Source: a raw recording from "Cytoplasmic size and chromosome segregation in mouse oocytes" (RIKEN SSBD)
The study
The authors artificially halve or double the cytoplasm of mouse oocytes, film them in meiosis I alongside controls, and ask whether cytoplasmic volume affects the acentrosomal spindle and chromosome segregation.

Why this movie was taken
It is one raw recording of many, made to compare oocytes of different cytoplasmic size. Whether this one is halved, doubled or control was not recorded, nor was the stage at the first frame. It was not selected for what it shows and may be uneventful. Left: confocal fluorescence, a maximum projection of 11 planes 4 µm apart, so depth is lost; green (EGFP) is probably spindle microtubules and magenta (mCherry) probably chromosomes, both inferred. Right: transmitted light, middle plane only. 200 frames, about 4.87 min apart, 0 to 968.8 min; field 53 µm, 0.119 µm per pixel, so a whole oocyte may not fit and other cells may be in view. Thirty-five frames are missing and black. Whole-field jumps are probably microscope re-centring. Images are smoothed, gamma 0.8, with fixed contrast per channel, so weak signal may be mostly background; bleaching is uncorrected.

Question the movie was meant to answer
How do the spindle and chromosomes behave over time in an oocyte of this cytoplasmic size, and does the cell divide during the recording?

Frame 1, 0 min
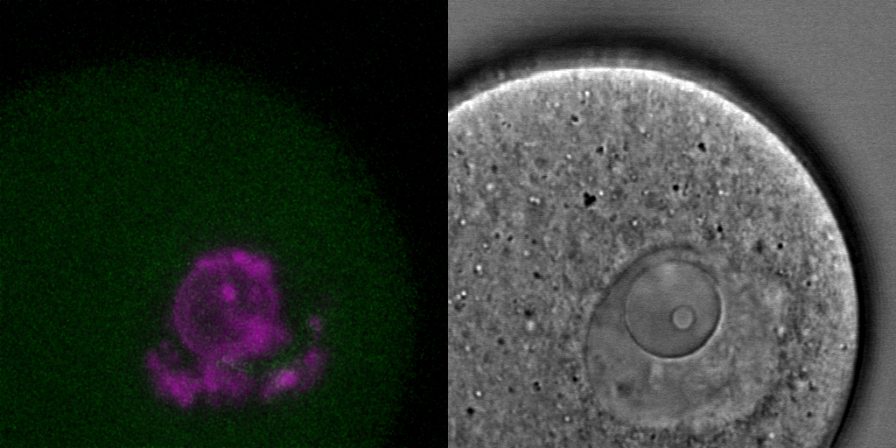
This is a fully grown mouse oocyte at prophase I, its paired homologous chromosomes still enclosed in a large nucleus, the germinal vesicle. Known from other work: when CDK1 activates, the envelope breaks down, the chromosomes condense, and microtubules nucleated by many acentriolar organizing centres sort into a bipolar spindle, which moves to the cortex so that anaphase expels a small polar body. The experiment asks whether cytoplasmic volume, by setting the supply of spindle material and diluting nuclear factors, alters spindle size, chromosome alignment and segregation fidelity.

Here meiosis has not visibly resumed. The germinal vesicle, roughly 23 µm across, still stands apart from the granular cytoplasm and holds a round nucleolus with an inner vacuole. The presumed chromatin marker rings the nucleolus and forms patches elsewhere in the nucleus, so the chromosomes are not yet discrete bivalents; the ring suggests the surrounded-nucleolus state typical of competent oocytes. The presumed microtubule reporter is weaker in the nucleus than around it, as expected if the envelope still holds, so the softer lower edge is probably focus. One small focus, about twice the cytoplasmic level, lies at that side of the nucleus. It is probably an organizing centre on the nuclear envelope, where these bodies are known to be stretched and fragmented before breakdown (PMC4501430); there is no spindle. The cortex is smooth, with no polar body in view. Its curvature implies a diameter near 60 µm, below the usual 70–80 µm, so this is possibly a halved oocyte, though only part is visible.

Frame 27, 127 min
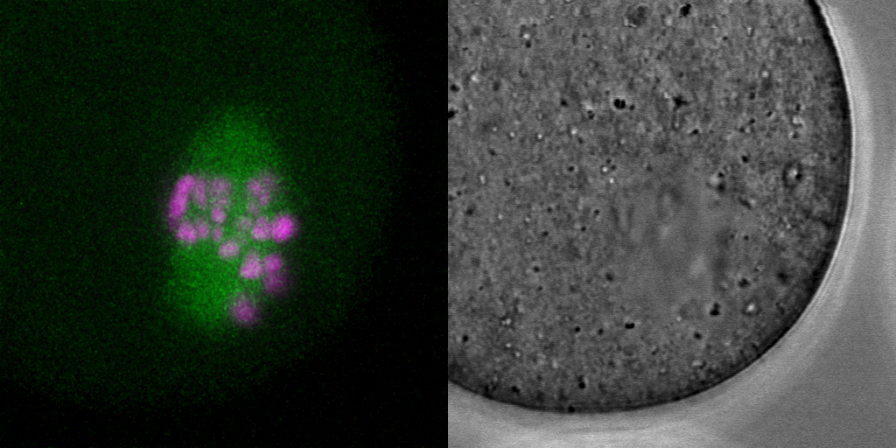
The oocyte has resumed meiosis and built a bipolar spindle. The germinal vesicle and nucleolus persist at 10 min, the nucleus still partly excluding the microtubule reporter. By 15 min both are gone, the exclusion has ended and the chromatin has condensed into a clump, so the envelope opened between these times.

The microtubule focus beside the nucleus stays with the chromatin and is a compact aster by 19 min; by 29–44 min microtubules surround the chromosomes. An acentriolar organizing centre joined by the chromosome-driven nucleation known from other work would explain this. Bivalents then spread over the microtubule mass and resolve individually by 83 min as it elongates, reaching about 30 µm near 105 min. By 127 min the spindle has settled to a barrel about 26 µm long and the bivalents cluster toward its middle, with one near a pole: prometaphase congression, not yet a metaphase plate. The spindle lies roughly parallel to the nearby cortex, with no clear migration or anaphase.

The cell tapers strikingly from 15 min, just as the nucleus breaks down, and is round again by about 58 min, possibly recovering from manipulation. Its arc implies a diameter near 60 µm both before and after, so "possibly halved" remains open.

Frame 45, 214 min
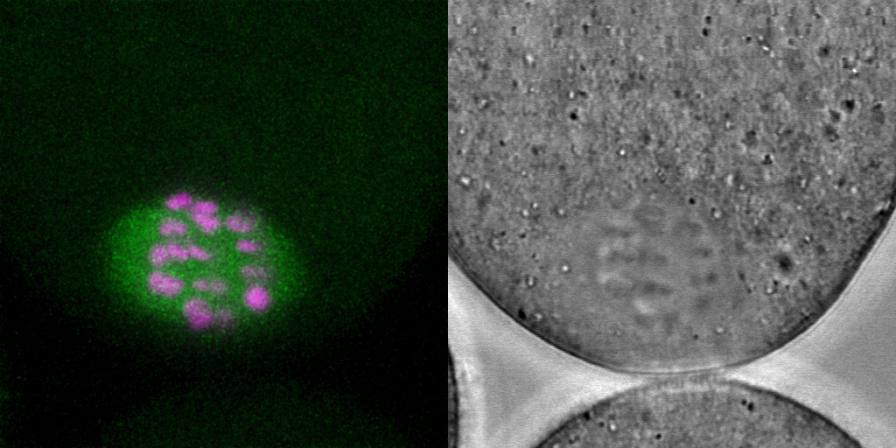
The oocyte remains in prometaphase I, with a bipolar spindle that is reorienting and a bivalent arrangement still short of a compact plate. By 156 min the bivalents form a loose, oblique band between the poles and the near-pole bivalent is no longer isolated, showing partial congression. By 200 min they spread around and over a rounder spindle, probably because it tilted toward the viewing axis, since projection turns a tilted plate or belt into a disc. Real loss of alignment is the alternative.

At 214 min the spindle is about 24 µm long and lies along the nearest cortex, and many bivalents stretch along its axis, suggesting poleward pull on homologues that are still joined. There are no separated sets, so no anaphase.

The gap between spindle and nearest cortex shrinks from roughly 9 to 5 µm. This could be early migration, which in mouse oocytes is actin-driven, but cell rotation or flattening against the neighbouring oocyte could contribute. The near contact between the two suggests zonae were removed.

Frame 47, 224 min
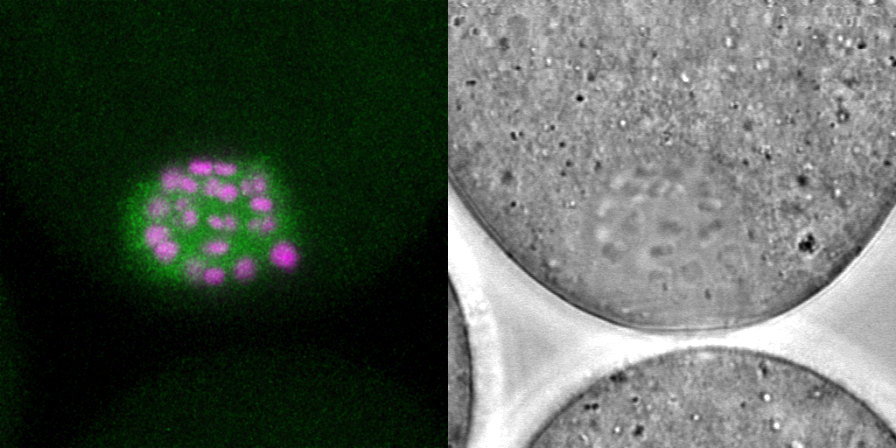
The oocyte is still in prometaphase I, and within 10 minutes its spindle has probably tilted further toward the viewing axis. The microtubule mass shortens slightly in projection, from about 24 to 22 µm, and looks rounder, while the bivalents go from axial streaks to a scattered disc with a partial ring around its edge. Slight shortening or loss of alignment could look similar. About 19 bodies can be resolved, close to the 20 bivalents expected in mouse and far from 40 separated homologues, so anaphase has not begun.

One compact, bright bivalent sits at the spindle's outer edge. It may be poorly congressed, or two may overlap in depth.

Migration has not clearly advanced: the spindle stays roughly 4–5 µm from the nearest cortex. The oocyte has moved slightly away from its neighbour and its flattened cortex has rounded, yet the gap persists, so flattening alone is a less likely reason for the earlier approach.

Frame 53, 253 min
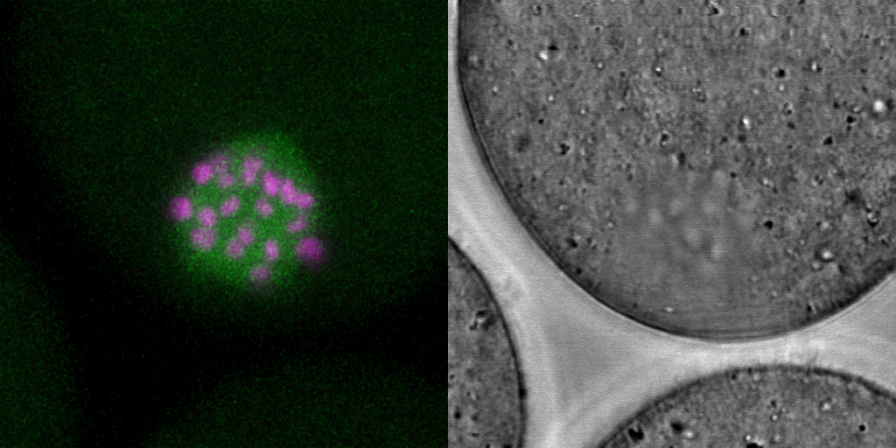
The oocyte remains in prometaphase I, and its spindle keeps turning until it is seen nearly end-on. By 243 min the bivalents form a rounded, well-spaced disc and the microtubule mass projects to about 17–19 µm, close to a spindle's width. The bivalents kept this order while turning, which favours tilt over the rapid shortening or loss of alignment I considered earlier. By 248–253 min microtubules reach past the disc on two roughly opposite sides, so the axis may be tipping back.

One bivalent stays at the spindle rim for the whole half hour, so it is one persistent body, probably poorly attached or slow to congress. I count about 18–20 bodies and no paired sets, so homologues are still joined.

The bivalents lose focus in the middle plane, so the spindle has shifted in depth or the whole cell has. The cortex remains about 5 µm away, with no clear migration. The cytoplasm between them holds few granules, possibly because spindle or actin structures exclude organelles.

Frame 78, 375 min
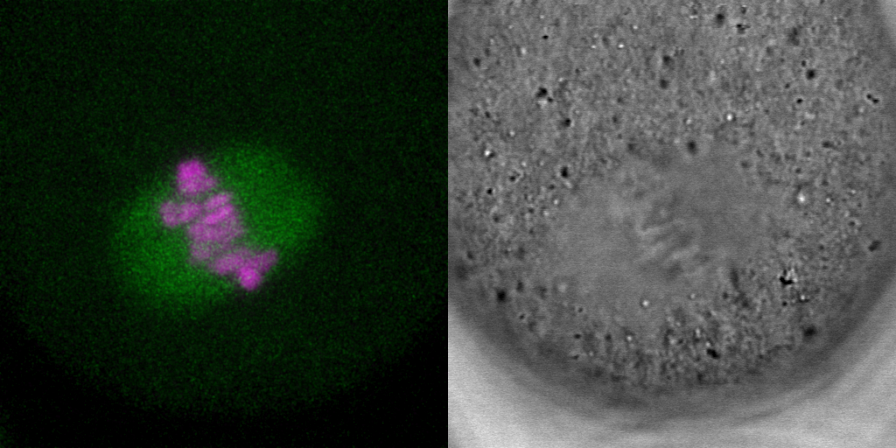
The oocyte has brought its bivalents into a metaphase I-like arrangement. From 292 min the spindle tips back toward side view, and the disc seen end-on at 253 min becomes a belt, then by 355 min a band about 5–6 µm thick across the spindle equator. Much of this apparent tightening is the change of view, but the band is more compact than the loose one at 156 min, so real congression probably contributed. In transmitted light the bivalents form stripes along the spindle axis, consistent with homologues under poleward tension.

The persistent rim bivalent turns out to lie at the plate's edge, so my reading of it as poorly attached is weakened. At 375 min the plate is less even, with a mass displaced toward one pole; misalignment and oblique viewing both remain possible. No sets have separated.

The spindle is again about 26 µm long. Granular cytoplasm now separates it from a more distant cortex, arguing against steady migration, although the cell has shifted relative to the focal plane.

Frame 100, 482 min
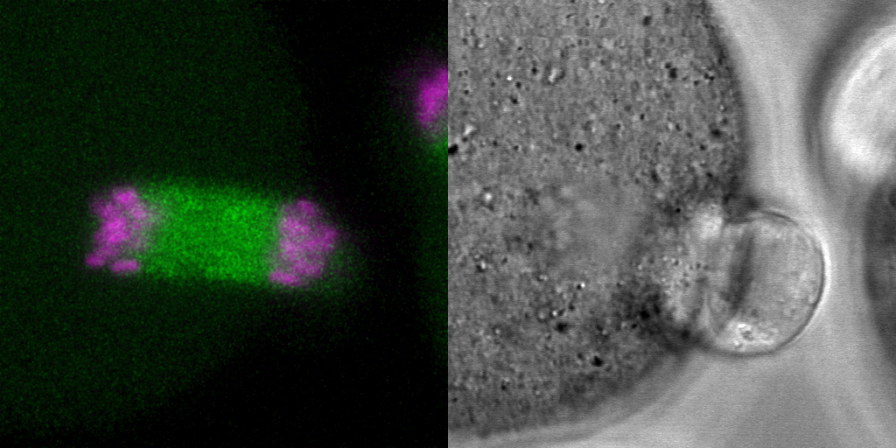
The oocyte divides its chromosomes. Anaphase I begins between 462 and 477 min, about 7.5 hours after the nucleus broke down. At 477 min two sets are already about 15 µm apart and the cortex bulges outward over the outer one; by 482 min they are about 22 µm apart, compact and joined by a broad, intense microtubule midzone. Known from other work: APC/C activation destroys securin and cyclin B, and separase then cleaves arm cohesin, releasing homologues together.

Before this, the bivalents form a tight plate by 409 min with one or two bodies off it, then look looser from 428 to 462 min, partly through tilt. No chromosome clearly lags between the sets, but projection prevents checking that the split is equal.

The spindle's cortical gap falls from about 10 to 4–5 µm by 428 min, now favouring late migration, though rotation could contribute. By 482 min it stands perpendicular to the cortex, with the outer set inside a protrusion roughly 17 µm wide. This matches the second phase of migration known after anaphase onset, when the spindle pushes out the membrane that is moulded around it (PMC7341875). The midzone is not yet pinched, so cytokinesis looks incomplete. A neighbouring oocyte shows a compact chromatin mass and a microtubule bundle beside a small round cell at its edge, so it is probably extruding a polar body too.

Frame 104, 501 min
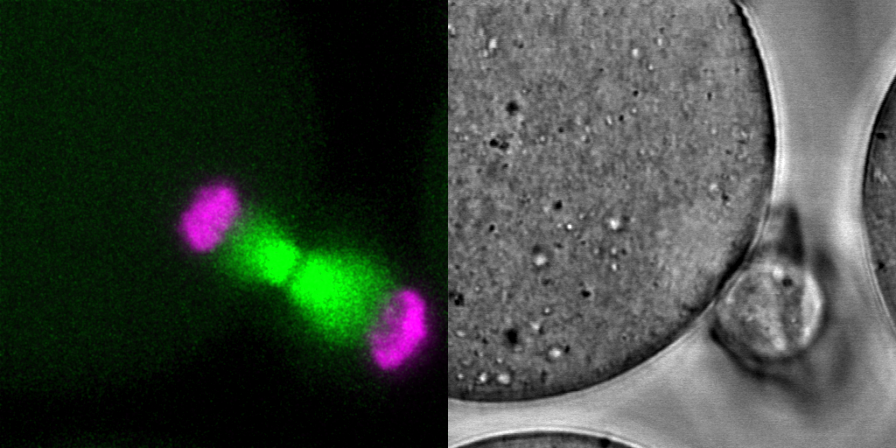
The oocyte pinches off its first polar body, with most of the constriction falling between 487 and 497 min. The chromatin sets move from about 22 to 26 µm apart, while the midzone narrows from roughly 12 to 5 µm. Furrow closure, driven in other cells by actomyosin around the central spindle, probably gathers these microtubules into the two bright cones now meeting at the waist. The dark stripe between them, faint at 487 min, resembles a midbody, where dense overlap proteins often exclude microtubule reporters. Its presence does not show a severed bridge, so abscission is unproven.

Each set condenses into a smooth, compact mass, with no lagging chromatin resolved between them. The outer set nearly disappears at 497 min, probably because it left the imaged depth, then returns.

The polar body is about 12 µm wide in this plane, beside a smooth, round oocyte whose arc implies a diameter near 63 µm. That makes a reduced cytoplasm plausible again, though not established.

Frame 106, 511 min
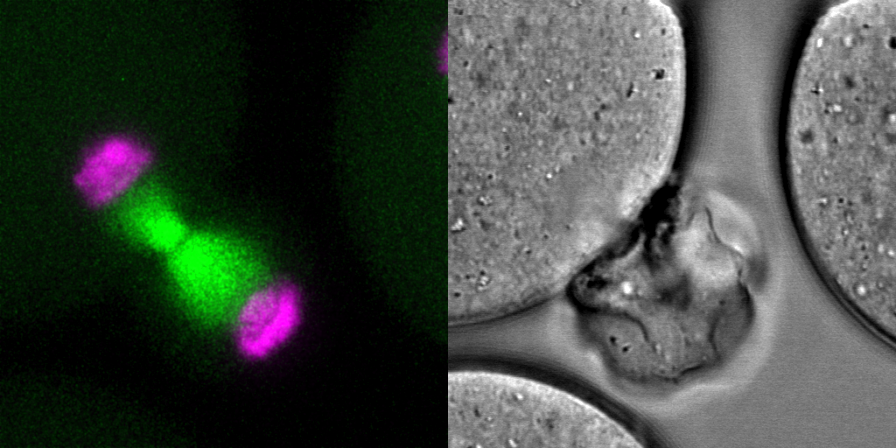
The oocyte holds in late telophase I rather than advancing visibly. The chromatin sets remain about 26 µm apart, and the two microtubule cones still meet at a narrow waist with a faint dark gap between them. Chromosome separation has therefore stopped or nearly stopped, and the midzone has probably matured into a stable midbody that keeps the cells linked. A persistent bridge cannot be told apart from two severed ends lying together, so abscission remains unproven.

The waist sits at the oocyte–polar body boundary, with one chromatin set on each side, confirming that the division put one set in each cell. The outer set shows a dimmer face toward the midzone, probably a tilted plate. No lagging chromatin is resolved.

The polar body now appears folded and about 21 µm wide. Such swelling in 10 minutes is unlikely; the changed focal plane probably cuts a broader, ruffled part, although real membrane ruffling could contribute. My 12 µm width therefore probably understated its size.

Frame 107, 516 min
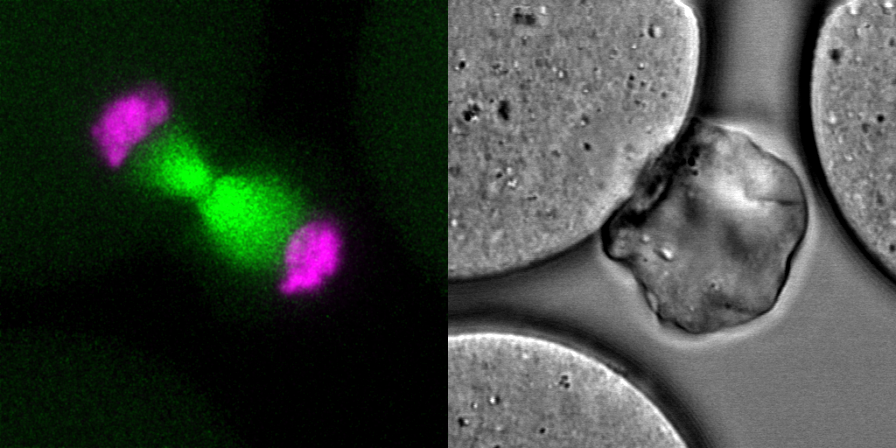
The oocyte and its first polar body remain in late telophase I, and the link between them is probably maturing without clear abscission. The chromatin sets stay about 26–27 µm apart while the whole division axis turns by several degrees. That suggests separation has ended and the joined pair is rotating together, along with the oocyte's shift in position.

The midzone microtubules still form two cones, but the oocyte-side cone is somewhat dimmer and the dark gap at the waist a little clearer. Early microtubule disassembly or a changing midbody could cause this, though one interval cannot exclude a depth change. The polar-body cone stays broader, as at 511 min.

Both chromatin sets now have a tapered corner, probably chromosomes at the plate edge seen from a new angle, not lagging ones, since none lies in the midzone.

The polar body, about 24 µm wide, has a rounder outline with fewer deep folds. Its surface may be relaxing after cytokinesis, or the focal plane may cut it differently.

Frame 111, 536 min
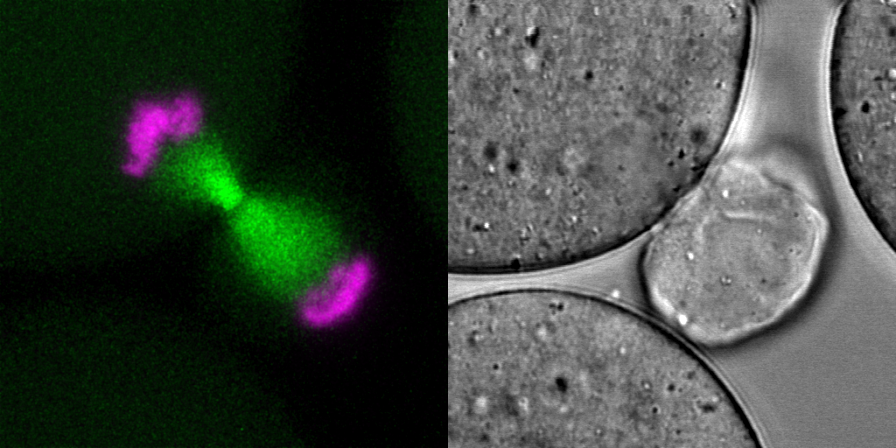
The oocyte and polar body are still linked in late telophase I, while the midzone probably begins to disassemble unevenly. The polar-body microtubules dim and spread into a longer fan toward their chromatin, whereas the oocyte side narrows to a thin bundle, brightest at its tip beside the waist. Microtubule loss away from a stabilised midbody overlap would explain this; bleaching or a change in depth could add to the dimming. The cones still meet at a narrow waist, so abscission remains unproven.

The chromatin sets now lie about 28–29 µm apart, but the axis also turns further, so slight elongation cannot be told from a flatter orientation. The polar-body set becomes a thin, curved plate seen edge-on, and the oocyte set a bent, two-lobed one, probably from tilt or loosening of the plate. Both stay condensed, consistent with the known passage to meiosis II without interphase, though no new spindle is visible.

The polar body is smoother and about 21–22 µm wide, supporting surface relaxation, although focus has also changed.

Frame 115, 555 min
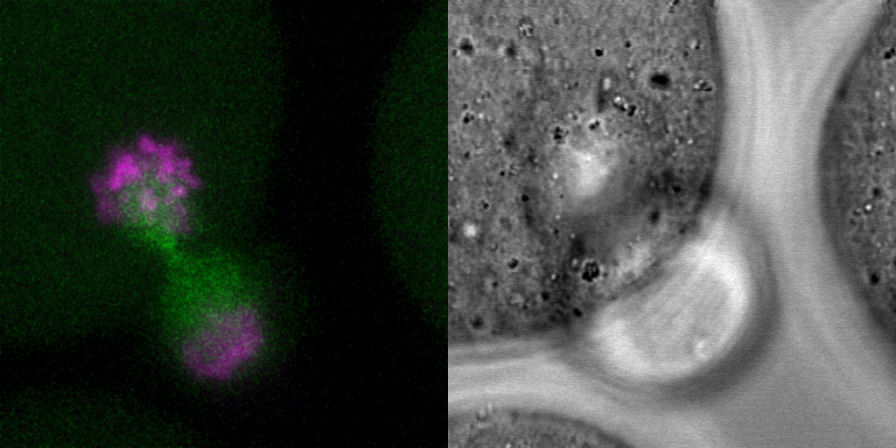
The oocyte and its polar body roll together out of the viewing plane, turning the oocyte's chromosome set nearly face-on. The two sets stay linked through the waist, but their projected separation falls from about 28 to 21 µm as the polar body loses focus. Tilt explains this better than chromosomes moving back together.

The oocyte set opens from a bent plate into a disc about 12–13 µm across, with separate chromosome bodies toward its rim and faint microtubules among them. Its width roughly matches the earlier plate's length, so the two-lobed shape at 536 min was probably partial tilt. The chromosomes stay condensed, and the resolved bodies also suggest a looser plate. Those microtubules could be the first of a meiosis II spindle or midzone remnants seen end-on.

The midzone dims mainly after 545 min, together with the polar-body chromatin, so greater depth probably accounts for much of it. This weakens my reading of disassembly; a thin link remains visible, and abscission is still unproven.

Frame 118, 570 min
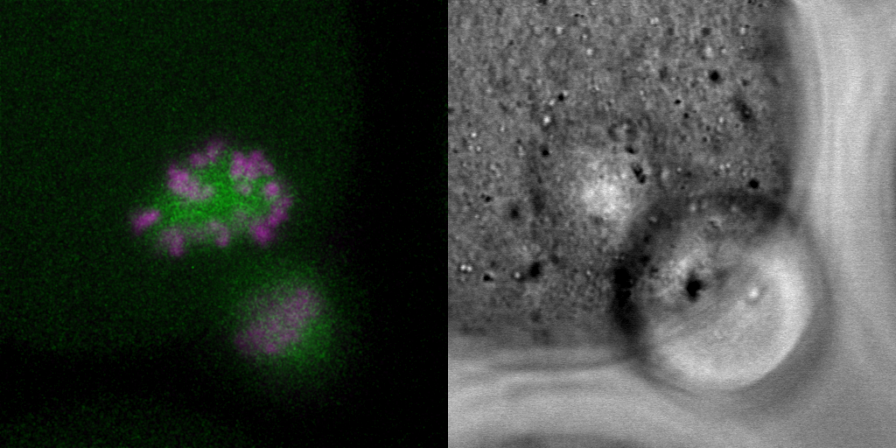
The oocyte has begun building its meiosis II spindle, which favours new assembly over midzone remnants as the source of the microtubules seen among its chromosomes at 555 min. At 560 min they are still a faint disc, but by 570 min a bright microtubule mass fills the centre and the chromosomes spread around it, widening the set from about 12–13 to 19 µm. This resembles the early meiosis I arrangement: microtubules probably grow near chromatin and push the chromosomes to the surface before bipolarity and congression. I resolve roughly 15–20 bodies, including one outlier, consistent with but not proving the expected 20 dyads. No interphase nucleus forms.

The polar-body chromatin stays a single compact, dim plate with diffuse microtubules, so the two sets now behave differently. The polar body, about 22–23 µm across, increasingly overlaps the oocyte in view while the sets' projected separation falls to 16 µm, supporting continued rolling. The midzone link is no longer visible, but disassembly, abscission and depth cannot be distinguished.

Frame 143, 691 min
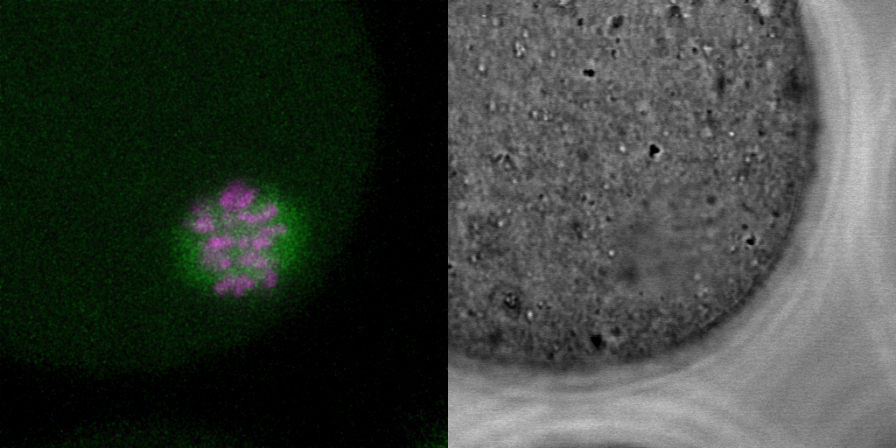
The oocyte rapidly makes its presumed meiosis II spindle bipolar, then congresses its chromosomes. By 574–579 min the mass seen at 570 min is already an elongated spindle about 22–23 µm long, with chromosomes scattered along its surface. It shortens to about 18 µm by 608 min; by 633 min the chromosomes form an irregular belt between two broad poles, more compact by 652 min. In meiosis I the same elongation took about an hour after the nucleus opened. Known from other work: bipolarization is slow in meiosis I and rapid in meiosis II, where cytoplasm enriched in factors such as PRC1 supports it (PMC7253481). The former outlier is no longer isolated.

The side-view spindle is about 20–21 µm long, shorter than the roughly 26 µm in meiosis I. Its axis turns progressively, then the plate opens by 691 min into a disc about 13 µm across. Microtubules remain on opposite sides, so tilt is likelier than lost alignment. No separated sets indicate anaphase II; persistence would fit metaphase II arrest, known to await fertilization, but arrest is not yet shown.

The spindle stays eccentric in a granule-poor zone. The polar body rolls across the face of the oocyte: its blurred outline passes over the spindle region and beyond, with faint chromatin last seen near 599 min. The two cells are therefore free to roll against each other.

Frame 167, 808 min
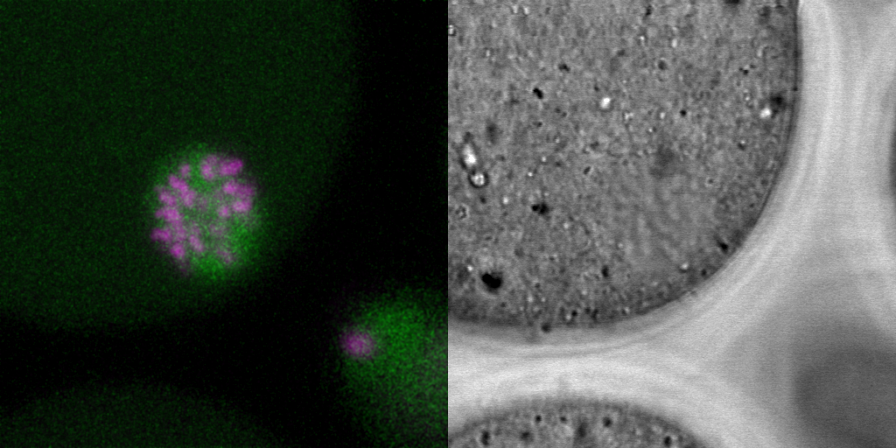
The oocyte now holds its second spindle with no sign of anaphase II, which strengthens the case for metaphase II arrest. The chromosomes stay in a loose disc about 12–14 µm across for nearly two hours, as roughly 17–20 resolved bodies. That fits the expected 20 dyads and not 40 separated chromatids, though overlap limits the count. Known from other work: Emi2 and the Mos–MAPK pathway restrain APC/C, keeping cyclin B and sister cohesion until fertilization.

The spindle remains tilted, seen close to end-on. From 730 min its microtubules extend mainly past the cortical side of the disc, and by 808 min more chromosomes lie around the rim than in the centre. Such a ring can occur in an end-on metaphase plate, but tilt could also produce it.

The spindle stays eccentric, about 4–5 µm from the cortex, with no second protrusion. A separate, reporter-bright body with a compact chromatin spot appears nearby. It could be a neighbouring cell or a detached polar body; its origin is unknown.

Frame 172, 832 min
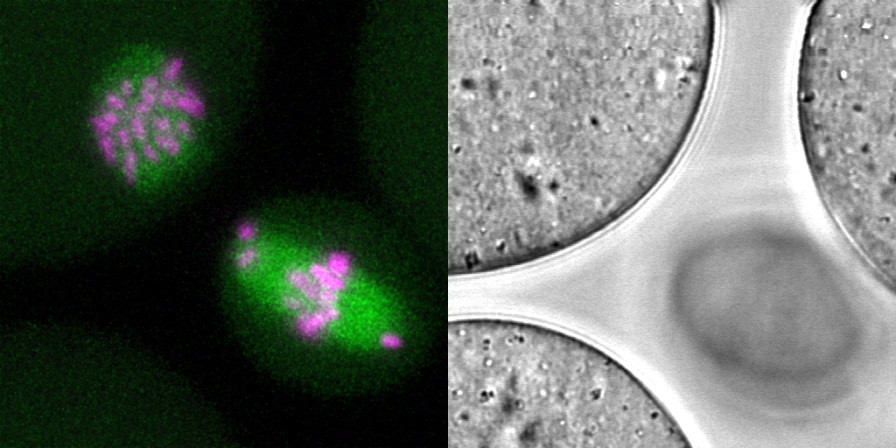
The oocyte still holds its second spindle without anaphase II, while the small cell beside it proves to have a bipolar spindle of its own. That cell is about 25 µm across, the size of a polar body. It could be the first polar body rolled back into view, but a neighbouring oocyte was probably extruding one nearby at 477–487 min, so its parent is open. It moves fully into the imaged field and depth from 823 min, so its spindle was revealed, not necessarily assembled, now. My "compact chromatin spot" at 808 min was therefore probably only a chromosome near one pole.

Its spindle is about 22 µm long and spans nearly the whole cell. Most chromosomes form an irregular belt midway, but two bodies lie near one pole and one near the other, suggesting failed congression. The cell's total chromatin signal is roughly equal to the oocyte's, as expected of a polar body, and each stray carries about one-twentieth of it, so each is probably a single dyad. A polar body inherits condensed dyads and M-phase cytoplasm, so it could build such a spindle; limited space or factors might impair alignment here.

The oocyte's disc remains 12–14 µm wide, with roughly 20 bodies and microtubules now visible on both sides, consistent with slight tilting during metaphase II arrest.

